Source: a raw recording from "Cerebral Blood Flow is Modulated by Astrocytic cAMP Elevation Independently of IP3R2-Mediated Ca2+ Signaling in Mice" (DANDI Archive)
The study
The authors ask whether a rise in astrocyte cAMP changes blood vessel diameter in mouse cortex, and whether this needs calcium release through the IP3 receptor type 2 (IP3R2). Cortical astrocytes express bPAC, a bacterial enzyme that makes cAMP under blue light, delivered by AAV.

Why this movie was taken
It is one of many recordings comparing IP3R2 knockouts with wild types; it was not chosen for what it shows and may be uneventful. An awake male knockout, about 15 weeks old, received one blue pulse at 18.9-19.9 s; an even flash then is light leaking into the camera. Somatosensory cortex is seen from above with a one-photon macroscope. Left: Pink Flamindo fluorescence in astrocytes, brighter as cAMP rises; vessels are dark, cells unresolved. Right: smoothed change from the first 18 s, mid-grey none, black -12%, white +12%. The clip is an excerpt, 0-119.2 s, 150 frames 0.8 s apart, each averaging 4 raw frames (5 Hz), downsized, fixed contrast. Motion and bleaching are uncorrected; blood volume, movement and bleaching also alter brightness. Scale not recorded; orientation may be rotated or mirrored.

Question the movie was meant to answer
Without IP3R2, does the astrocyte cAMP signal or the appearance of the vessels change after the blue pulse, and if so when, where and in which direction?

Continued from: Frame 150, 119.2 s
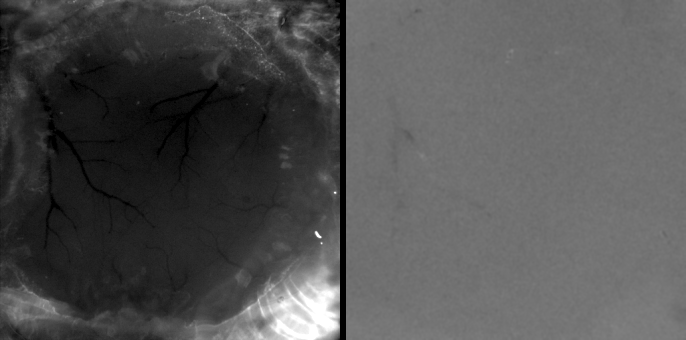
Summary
Astrocytes lie between neurons and blood vessels, so cAMP made inside them could alter vessel tone. Here bPAC makes cAMP directly under blue light, bypassing astrocyte receptors, and phosphodiesterases are known to clear it. Before the pulse, astrocyte Pink Flamindo wavered by only one to two percent, including a probable movement at 15.2 s. The light leak swamped the signal at 19.2 s and its tail still inflated it at 20.0 s. By 20.8 s the margins were back near baseline, but Pink Flamindo in the lower cortex was nearly 6% up; it stayed near 7% from 22 to 28 s, which favours new cAMP. It was about 6% up at 32.0 s and 4.5% at 44.0 s. A probable movement at 55-57 s was followed by a drop to about 2%, partly reversible, and the signal was near baseline from about 66 s and below it by 79 s. Vessels brightened less than the tissue while the signal was high, as expected without astrocytes inside them. Their traces also paled or darkened briefly, often with probable movement or general dimming, but no vessel visibly changed width. Movements at 64, 80 and 95-97 s brought no new cAMP rise.

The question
Partly. Without IP3R2, the astrocyte cAMP signal probably does rise after the pulse: Pink Flamindo is already up at 20.8 s, across the exposed cortex but most in its lower part, and fades over about a minute (22.4, 32.0 and 44.0 s). Whether it climbs further between 20.8 and 22.4 s is unsure, because about half of that change is shared flicker. A slow blue-light effect on the sensor is not excluded, because this recording has no bPAC-free control. Two wild-type recordings from the same dataset also rise and fade on a similar time scale, but too few to compare sizes. For the vessels, I saw no dilation or constriction locked to the pulse. The left tree darkens intermittently, as at 32.0 s, but similar brief traces occur before the pulse and late in the movie. A dark patch at the origin of its oblique branch lasts from about 61 s to the end; slight displacement of the brain explains it better than dilation, though extra blood is not excluded. Small diameter changes could be missed, and the role of IP3R2 in vessel responses remains untested here.

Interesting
1. The lower cortex responds more than the upper, and this excess, steady near 2.5-3% until about 54 s, is almost gone by about 79 s. I am fairly sure of the pattern, but not whether it reflects bPAC or sensor expression, light dose or cAMP clearance. Mapping expression and light, then blocking phosphodiesterases, would separate these; slower decay under the blocker would support clearance.

2. The rise is nearly complete within about a second of the light ending, then holds for several seconds. I am fairly sure that the extra brightness at 20.0 s is mostly the pulse's tail, since it appears outside the cortex too. Fast bPAC synthesis could explain the rest, but a sensor photoeffect could mimic its start. Mice with Pink Flamindo but no bPAC, given the same pulse, should lack the lasting signal if it is cAMP.

3. Probable movements at 15, 56, 64, 80 and 96 s each brighten the upper right margin, then the cortex dims within about two seconds; between 85 and 92 s separate vessel trees darken together three times. I am fairly sure of the movements, because fixed window features shift. Blood filling, independent of bPAC, could explain the dimming, but my confidence is low because brain or focus shift can look similar. Motion-corrected imaging with locomotion tracking, a haemoglobin-sensitive wavelength and measured diameters would test it.

